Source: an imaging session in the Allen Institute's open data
# A motor cortex neuron that fired hardest after the water it was meant to earn

For 21 minutes, one neuron in a mouse's motor cortex controlled the animal's water supply. Its activity pulled a drinking port toward the mouth. Mice usually learn this arrangement within minutes. This one did not, although the neuron was capable of strong, sustained activity. The cell's largest signals of the task came after the mouse had finished drinking, when they could earn nothing. Twice it stayed bright for half a minute and held up the next trial.

Its neighbours were far from indifferent to the task. Many answered single steps of the port, each under a millimetre, in about a fifth of a second. The session therefore shows a circuit that received the feedback and had a usable output cell, but did not bring that cell's timing under the task's control.

## The circuit and the task

Layer 2/3 of primary motor cortex combines sensory and other long-range input and passes excitation to layer 5, whose neurons project toward the brainstem and spinal cord. In natural movement it is hard to say what any one of its cells contributes. A brain-computer interface removes that doubt by making one chosen cell, the conditioned neuron, the sole cause of an outcome.

Here 24 hand-picked excitatory neurons, 125 micrometres deep, were imaged about 19 times a second in a head-fixed adult male mouse. They carried GCaMP6s, a slow calcium indicator that brightens when a cell fires. Responses below are percentage rises over resting fluorescence, and "active" means at least double the resting level. A rest period of 3.6 minutes preceded the task.

Each trial began with the port withdrawing and a sound cue. For the next ten seconds, the port advanced in steps of 0.68 mm whenever the conditioned neuron exceeded a threshold, and stronger activity made it step faster. After about nine steps a lick released water. A pause followed every trial, and the next trial waited until the neuron was quiet.

In the published study of this task, conditioned neurons were chosen for being active but only weakly tuned to the trial start. Success rose within tens of trials and the conditioned neuron's response roughly doubled by trial 40, while most neighbours changed little (Daie and colleagues, 2026, preprint, PMC12991118). Unless another source is named, the measurements below come from this one session, and the mechanisms are interpretations.

## The conditioned neuron did no better than chance

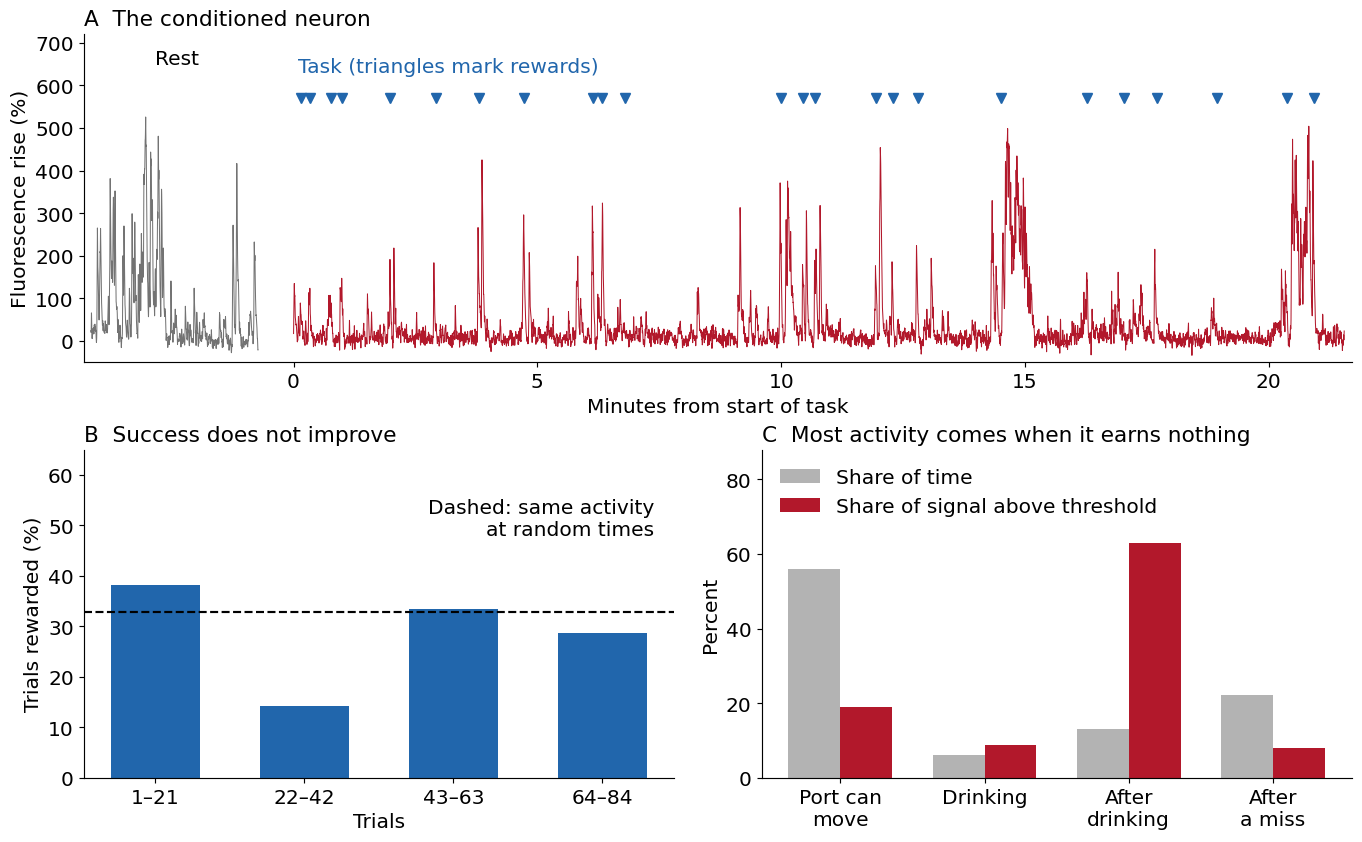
The mouse earned water on 24 of 84 completed trials, or 29%. Successive quarters of the session brought 8, 3, 7 and 6 rewards. Successful trials took a median of 5 seconds and did not get faster. While the port was free to move, the neuron's mean signal in the four quarters was 23%, 18%, 25% and 22%.

The timing of its activity gave no advantage. A simulation of the port, tuned to match the real outcome on 95% of trials, earned about 28 rewards when fed the same activity at random times, with a range of 22 to 32. Fed the neuron's activity from the rest period, it succeeded on 63% of attempts. The cell was active for 27% of the rest period and 10% of the task. While it could move the port the figure was only 4%, partly because those periods began when it was quiet and ended once it had fired enough.

The contrast with rest needs care. The resting activity was concentrated in the first 100 seconds, and the remainder would have succeeded only about 30% of the time. The cell may simply have been caught in an unusually busy spell.

Two dull explanations fall short. The mouse was still interested in water, since it collected every reward, with a median delay of 0.09 seconds. The image did dim, by 18% in this cell, but the threshold was lowered in step. Correcting the simulation for dimming gave 8, 4, 10 and 8 rewards by quarter, still with no clear rise. The likeliest reading is that rewards came from bursts the cell would have produced anyway.

## Its bursts came in runs, and the strongest followed drinking

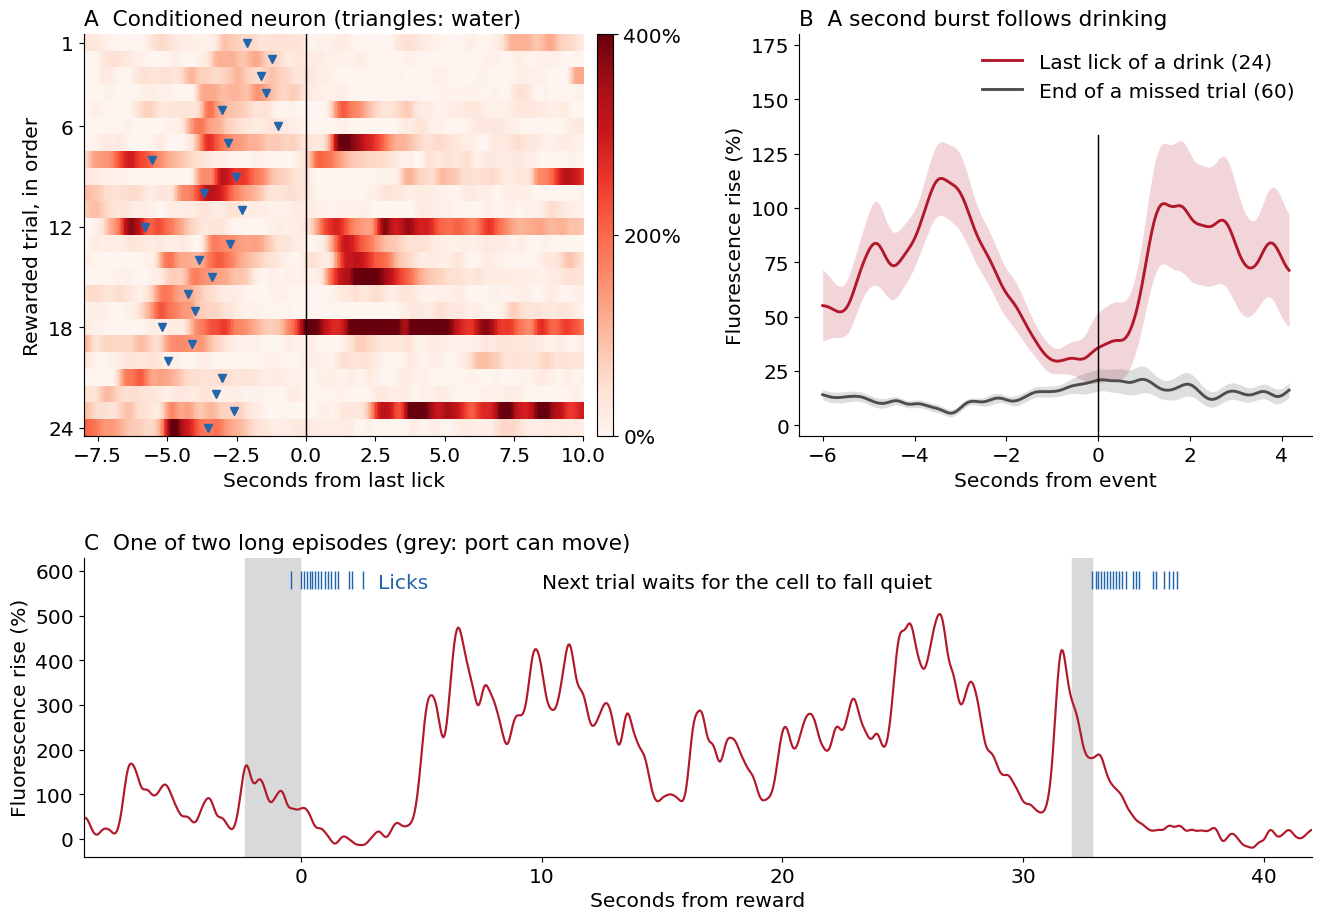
On a typical rewarded trial the neuron gave a burst that brought the port in, then fell back toward baseline while the mouse drank. After 9 of the 24 drinks it gave a second large burst, exceeding 150% within three seconds of the last lick. After the other 15 it stayed nearly quiet. Random timing predicts between three and four such bursts (p = 0.004), and they followed only 4 of the 60 missed trials and none of seven bouts of dry licking.

The second bursts typically rose about a second after the last lick. Their median peak was 320%, against about 200% for reward-earning bursts that cleared the same 150% bar. In eight of the nine cases the second burst was the larger of the pair.

Drinking need not have been the cause, because every drink followed activity in this cell and its bursts came in runs. Of bursts that arose from quiet, 7 of 16 that earned water were followed by another large one four to eight seconds later. So were 3 of 15 that earned nothing, which is not reliably fewer (p = 0.25), and 6 of 11 at rest, with no water at all.

Twice, late in the session, the burst became an episode, lasting 37 seconds on one occasion and 30 on the other. The mouse did not go on licking the port. Sixteen of the 23 neighbours sat below their usual level, while the same six ran at roughly two to four times theirs on both occasions. The brain moved no more than usual. Neither general excitation nor movement of the image accounts for these episodes. A similar one, of 33 seconds, had occurred at rest, so the task did not create this mode of firing.

The interval after drinking made up 13% of the session and held 63% of the neuron's signal above threshold. The periods when the port could move made up 56% and held 19%. The first share is inflated because the task waited for the cell to stop. Without the two long episodes, the interval after drinking still held 32% of the signal in 9% of the time, and the periods when the port could move held 36%.

One plausible mechanism is that this cell is favoured by a settled state, which licking interrupts and which returns after a drink. Whole-cell recordings have shown that some deep-layer motor cortex neurons fire more in quiet wakefulness than during movement (Schiemann and colleagues, 2015, PMC4451462). The cell might instead follow swallowing or a change of posture, since seven neighbours also brightened when licking stopped. Nine bursts are too few to tell whether their timing is set by the end of licking, the water or the preceding burst.

## A single step of the port reached the local circuit

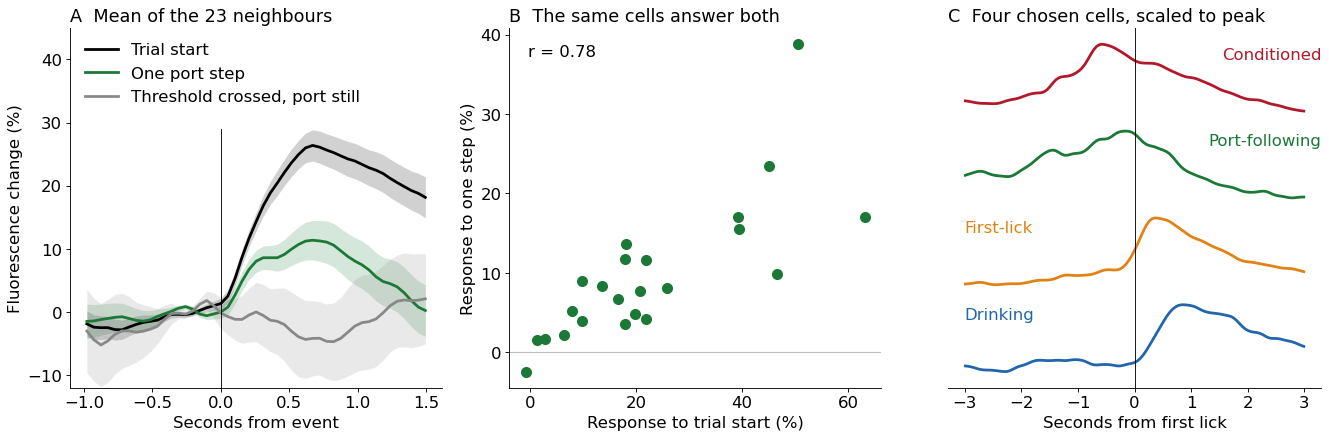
The start of a trial was the most widely shared event. Nineteen of the 24 cells brightened reliably, the strongest by 63%, and the neighbours' average rose on 75 of 84 trials. The conditioned neuron responded too, but ranked seventeenth, at 12%, as expected if it was chosen for weak tuning to the cue.

The port's own steps provided a finer test. After 67 isolated steps, about 10 of the 23 neighbours responded reliably. The average across all neighbours reached half its height in about 0.2 seconds and peaked at 11%, a little under half the response to a whole trial start. Cells that responded strongly to the trial start also responded strongly to a step, with a correlation of 0.78.

Since the conditioned neuron causes the steps, the neighbours might simply have been firing along with it. But these isolated steps came from flickers of its signal, with no burst behind them. On 16 occasions between trials a similar flicker crossed threshold while the port stayed still and the mouse was not licking. In the following half second the neighbours changed by −1%, against +7% after a real step (p = 0.02). The port's movement appears to be what mattered.

After misses, the trial-start response was unrelated to how far the port had to withdraw (rank correlation 0.05). It may mark that something has happened, more than how much, or follow the unchanging sound cue. The whiskers are another likely route, since in the published task a pole on the port gives them feedback. The mouse also seems to have stirred: half a second to a second after a step or trial start, brain shifts above a micrometre rose from 18% to 39% of measurements. Much of the response was shared across cells and may include light from surrounding axons and dendrites. With the shared part removed, six cells still stood out at trial start and three after a step.

The feedback was also partly misleading. Of 420 steps, 37% occurred while the neuron's smoothed signal was clearly below threshold, probably because measurement noise briefly pushed it over. Such steps made up 65% of those on missed trials and 11% on rewarded ones. A circuit sensitive to single steps was being told about many that reflected little or no firing. This may have made the cause of the port's movement harder to discover.

## Different cells marked the approach, the first lick and the drink

On rewarded trials, four cells chosen for their clear timing peaked one after another around the first contact of the tongue. The conditioned neuron reached half its peak 1.1 seconds before the lick, ahead of the port's arrival as the task requires, and peaked 0.6 seconds before it. A second cell climbed alongside it and peaked just before contact. A third reached half its peak at the moment of contact, and a fourth 0.3 seconds afterwards.

This looks like a chain that prepares a movement, but nothing shows that these cells drive one another, and the first link probably runs through the apparatus. The second cell rose by 60% during 21 bursts of the conditioned neuron that moved the port, and by 3% during 12 bursts with the port still. It was apparently following the port, or the mouse's reaction to it.

The third cell belonged to the act of licking. On seven near misses, the port stopped just short and the mouse licked it repeatedly without getting water. This cell responded on all seven, by 170% on average, compared with 110% on rewarded trials. It therefore needed no reward, and its rise at or just before contact fits a signal for the tongue's first reach. The fourth cell leaned the other way, rising by about 110% after water and 45% after dry licks, though with so few near misses that difference is uncertain (p = 0.07).

Part of the circuit then quietened during drinking. Two to three seconds after the water, five cells were reliably below their session average and only two were above it. Here the approach and the start of the action engaged more cells than its continuation.

There was little evidence of earlier preparation. Activity in the second before a trial predicted success on held-out blocks of trials with a score of 0.64, where 0.5 is chance and 1 is perfect. That was not reliably above chance (p = 0.09).

## Three cells switched on with the task and then faded

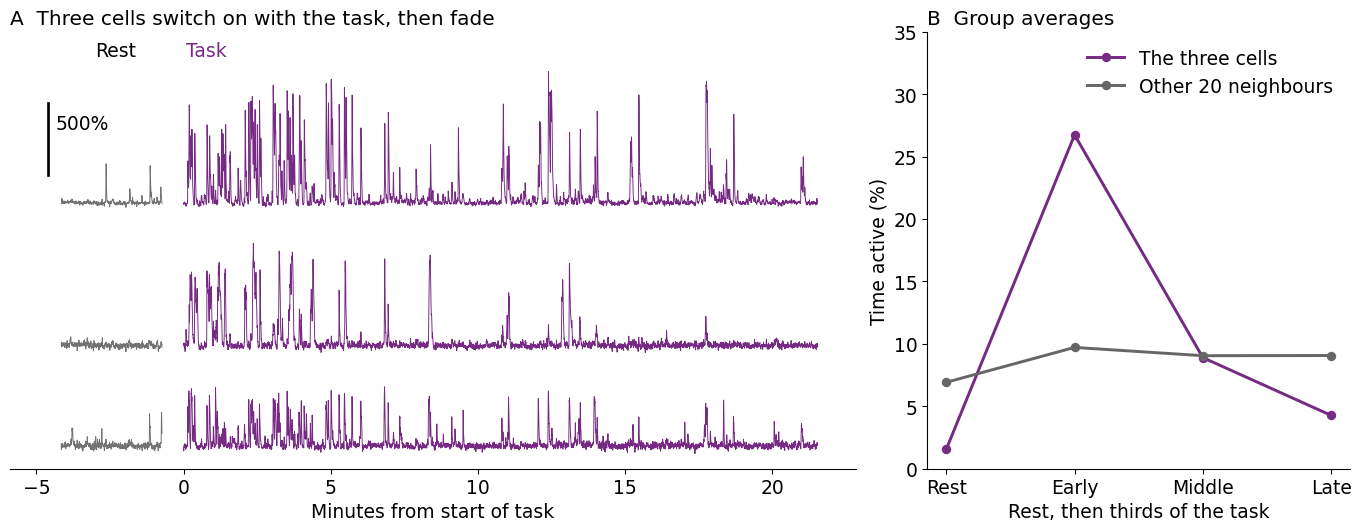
The most striking change over the session belonged to three cells, singled out for this pattern, that had no control over the port. At rest they were active 1.6% of the time. In the first third of the task this jumped to 27%, then fell to 9% and finally 4%. One went from no activity at rest to 25%, and back to 0.5%. The other 20 neighbours averaged 7% at rest and 9 to 10% throughout the task, although individual cells rose or fell.

The three tended to fire together, with correlations of 0.40 to 0.66, against 0.09 for a typical pair. They were separate cells, each with events of its own. Loss of focus is an unlikely cause of the decline, at least for the strongest, whose largest events were 870% early and 860% late. Its events simply became rarer.

The trio and the conditioned neuron were seldom active together, but largely because the trio was busiest early and the neuron's long episodes came late. Their weak negative correlation of −0.12 shrank to −0.05, within chance, without those two episodes. There is no good evidence that they competed from moment to moment.

The trio did not simply follow licking. It was quiet early in a drink and often came on as the drink ended, yet 72% of its active time lay seconds away from any contact with the port, much like the session as a whole. A reasonable guess is that it reports a restless behaviour, such as grooming or reaching for the port, which subsided as the mouse settled. If the mouse had trained before, it could also reflect a strategy that had worked with another neuron and was now being abandoned. In either case, its fading brought no gain in rewards.

## Cells that ignored the task were not silent

Three of the 24 cells showed at most marginal rises at the trial start, port steps, the approach to licking, water or the end of drinking. All three were active in other ways.

One produced ten large events at scattered times, reaching 880%, among the biggest signals in the session. A second was active 12% of the time and became quieter during drinking. The third roughly tripled its mean signal during the conditioned neuron's two long episodes, as one of the six neighbours that joined them. Those episodes therefore involved a group of neurons and were not the quirk of one. The group was not fixed, however, since only one of the six rose during the episode at rest.

Together, the 23 neighbours predicted only 20% of the variation in the conditioned neuron's signal over held-out stretches of time, about the same as for a typical cell here. Most of its activity was not shared with this small sample. Because the cells were hand-picked, the proportion that responded to the task is probably higher than in the layer as a whole.

## What this session suggests

The conditioned neuron could fire far more strongly than the task required, and the surrounding cortex registered the movements of the port. But the cell's strongest activity came in runs, after drinking and at rest, while the cue that excited its neighbours barely moved it. Activity after reward is not in itself a mark of failure, since it also delayed the next trial in the published mice that learned. What was missing here was any growth during the trial.

The published account holds that learning reroutes preparatory activity, through local changes in connectivity, toward the neurons that control the port. A cell tied to a settled state may be a hard target for that process, because waiting alertly for water could work against the state that favours it. This remains a guess. Scarce rewards and noisy feedback could also explain the failure, and a longer session might have ended differently.

Body movement and arousal were not measured in the data examined. Brain motion explained about 1% of the conditioned neuron's variation, but up to 20% in some neighbours, so their responses may partly reflect movement. The task program also reserved part of each pause for blue-light stimulation, and seven of the nine second bursts began in that slot. The cells showed no flash artefact and no response in the same slot after misses, but whether any light was delivered is unknown. The idea of a settled state makes a testable prediction: cells that favour rest and the aftermath of drinking should be harder to condition than equally active cells that favour the trial itself.

